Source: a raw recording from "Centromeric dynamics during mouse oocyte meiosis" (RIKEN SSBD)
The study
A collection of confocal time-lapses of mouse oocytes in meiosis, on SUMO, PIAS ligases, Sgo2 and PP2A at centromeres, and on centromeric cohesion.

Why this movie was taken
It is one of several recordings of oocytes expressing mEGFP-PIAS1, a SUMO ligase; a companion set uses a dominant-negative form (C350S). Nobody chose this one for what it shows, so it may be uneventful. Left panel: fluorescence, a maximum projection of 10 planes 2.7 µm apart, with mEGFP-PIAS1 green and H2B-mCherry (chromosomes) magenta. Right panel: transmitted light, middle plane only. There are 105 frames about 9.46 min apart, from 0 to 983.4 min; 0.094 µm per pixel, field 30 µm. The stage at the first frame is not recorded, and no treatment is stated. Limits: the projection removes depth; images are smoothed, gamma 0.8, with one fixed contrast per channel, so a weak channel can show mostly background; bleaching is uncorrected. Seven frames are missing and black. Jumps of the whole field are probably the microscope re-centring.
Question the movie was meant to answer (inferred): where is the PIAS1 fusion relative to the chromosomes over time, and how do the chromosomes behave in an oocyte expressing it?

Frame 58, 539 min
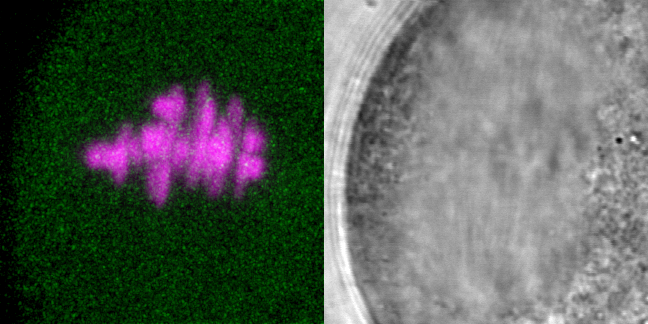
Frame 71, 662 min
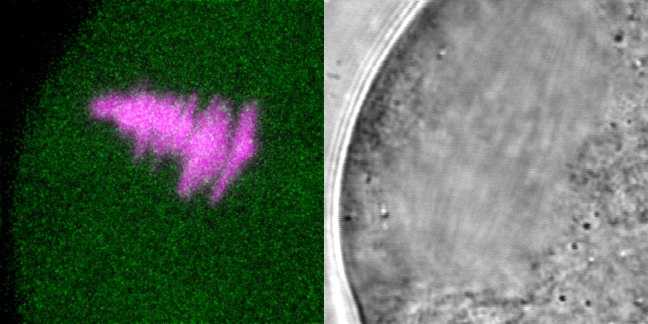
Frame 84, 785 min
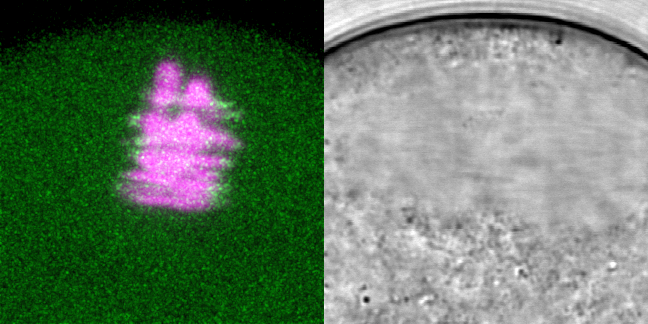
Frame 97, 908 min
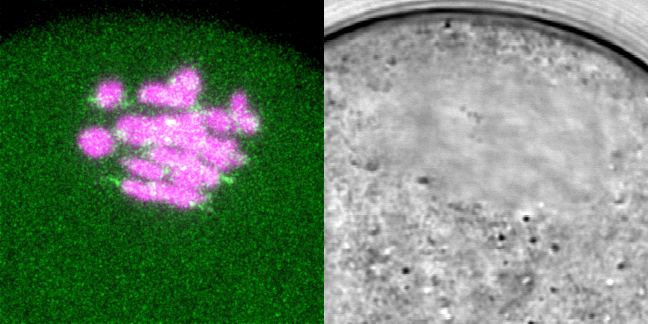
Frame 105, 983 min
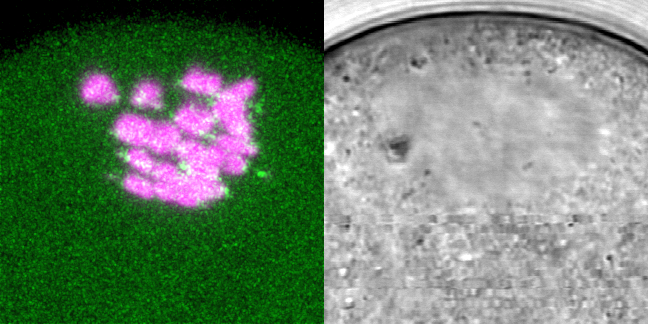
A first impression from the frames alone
PIAS1-positive threads reach poleward beyond the H2B-rich chromosome bodies. In the frames, thin mEGFP-PIAS1 extensions project up to about 2 µm beyond the bright H2B-mCherry. They lie along the rod axis on both flanks at 813 min. One at the inner edge of the group is still present at 898, 908, 927 and 955 min, when many other bivalents have become short and thick. Bleed-through cannot explain signal where H2B is weak. By inference this is either pericentromeric chromatin pulled into a thread too thin for H2B-mCherry to register, or PIAS1 on kinetochores or kinetochore fibres. The second would be a location not implied by chromosome binding. If it is chromatin, PIAS1 gives a live view of centromere stretching that the histone marker misses.

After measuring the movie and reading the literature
PIAS1 marks thin tails beyond chromosomes, one oocyte
In 1 of 6 mouse eggs filmed, which did not finish its first meiotic division during the film, the SUMO enzyme PIAS1 lights up thin tails reaching up to about 2 µm beyond chromosome ends; most tails measured also hold faint histone, so they may be stretched chromatin near the centromeres, but this was not tested.

The tests that would settle this, separate planes, a centromere marker, tubulin and microtubule removal, cannot be run on these files. What follows is what the pixels allow.

Mouse centromeres sit at chromosome ends, so in meiosis I the pole-facing ends are where the spindle pulls. The first reader saw PIAS1 threads there and proposed either chromatin that the histone marker misses, or PIAS1 on kinetochores or fibres.

The threads are real, in 1 of 6 movies. They show in the green channel alone, on both flanks at frames 86-88, and recur at the inner edge late. A strict detector finds about 1.9 per frame after frame 73 and none in 38 readable frames from 30 to 72, though PIAS1 signal also rises with time. In seven profiles, from about four rod ends, PIAS1 tips lie 0.75-2.26 µm past the H2B half-maximum.

The histone marker does not generally miss them. A faint H2B tail, 7-17% of body signal, lies under those seven and ends about as far as PIAS1. Of nine profiles drawn, one was unreadable and one, upper 87 R, shows PIAS1 with almost no H2B above its sides; that one speaks against the reading. So does the greater width of H2B than PIAS1 in six of seven, which allows blur. Crosstalk is about ten times too small, and one fixed channel shift cannot act on both flanks.

Projection remains the main weakness. Each channel is a maximum over planes 2.7 µm apart, so PIAS1 and H2B that overlap here need not share a plane, and dim H2B could be out of focus. Repeated alignment over frames makes this less likely without excluding it.

The best reading, about 65%, is thinned centromere-proximal chromatin carrying PIAS1. Its PIAS1:H2B ratio is roughly 8-19 times the body's in seven hand-picked profiles. Centromere identity, pulling as the cause, and any role of PIAS1 are untested. PIAS1 patches in sibling oocytes after anaphase I are consistent but unscored.

None of five other movies repeats the threads clearly. L14, also unseparated to the end, has a long H2B rod without PIAS1-rich tails, and short-lived thin H2B tails without PIAS1 occur elsewhere. Mutant movies are uninformative because that fusion barely labels chromosomes.

The source paper was not available. The nearest opened paper, a review of centromere architecture (PMC11266386), covers force-bearing centromere chromatin; what is left is one oocyte in which PIAS1 marks such tails.

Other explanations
1. PIAS1 on kinetochores or kinetochore fibres rather than chromatin: about 18%. For: axial position, tip-bright blob in 88 L, the upper 87 R thread with little H2B. Against: H2B under 7 of 9 profiles, generally as far as PIAS1. Untested without tubulin or Hec1. A chromatin tail ending in a PIAS1-bearing kinetochore overlaps with the preferred reading and is unresolved (small H2B knobs in 87 L, 88 L, 99 L).
2. Projection: PIAS1 and faint H2B from different planes lying over each other, or a tilted, out-of-focus arm: about 12%. For: each channel is projected separately from planes 2.7 µm apart, and the H2B tail is broader than PIAS1. Against: repeated alignment on the same axis in several frames. Cannot be excluded.
3. Crosstalk, channel offset or movement between exposures: about 5%. Against: crosstalk about ten times too small, both flanks, shifts <=3 px. Movement of single chromosomes between exposures was not measurable.

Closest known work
Nearest opened: PMC11266386 (passages only), a review of vertebrate centromere architecture; its abstract speaks of withstanding spindle forces and its references include kinetochore stretching, the chromatin spring and PICH-coated anaphase threads. Same: force-bearing centromere chromatin. Left as new: PIAS1 on thin tails in a live meiosis I oocyte, 1 of 6 movies, centromere identity untested.
PMC8486315 (opened, passages): TRF1 depletion in mouse oocytes impairs inner centromere and kinetochore; notes centromere next to telomere in mouse. Differs: no PIAS1 thread in passages seen.
PMC7617577 and PMC8629431 (opened, passages): nothing on SUMO or PIAS1 threads in passages returned.
PMC4125069 (abstract only): tension stretches chromatin around centromeres; differs in system and markers.
PMC5222697 (abstract only): C. elegans PIAS ligase GEI-17 and a ring complex between homologues in oocytes; not poleward tails.
PMC1762334 (abstract only): PIASγ loss causes metaphase block in human cells; mitosis, other paralogue, no threads.

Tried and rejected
A looser detector (4.5 SD, no contact rule) gave 37 blobs in frames 10-72, with H2B above 1.3 times halo in only 30%; it was replaced by that of a check, whose stricter thresholds were chosen after seeing those results. Even in frames 73-105 the looser detector found H2B above 1.3 times halo in only 51% of 253 blobs, which is less favourable than a check. Profiles at frame 96 (neighbours) and 87 R upper (crowded, little H2B excess) were left out of; the latter counts against the reading. Order of events is unresolved: thin H2B tails are 0.05 per frame in 50-72 and about 1 per frame after 73, while PIAS1 signal also rises through the film, so earlier absence of PIAS1 threads is partly sensitivity. Labels in a check reading 'L16' for the green-only object refer to folder other3, which is L4.

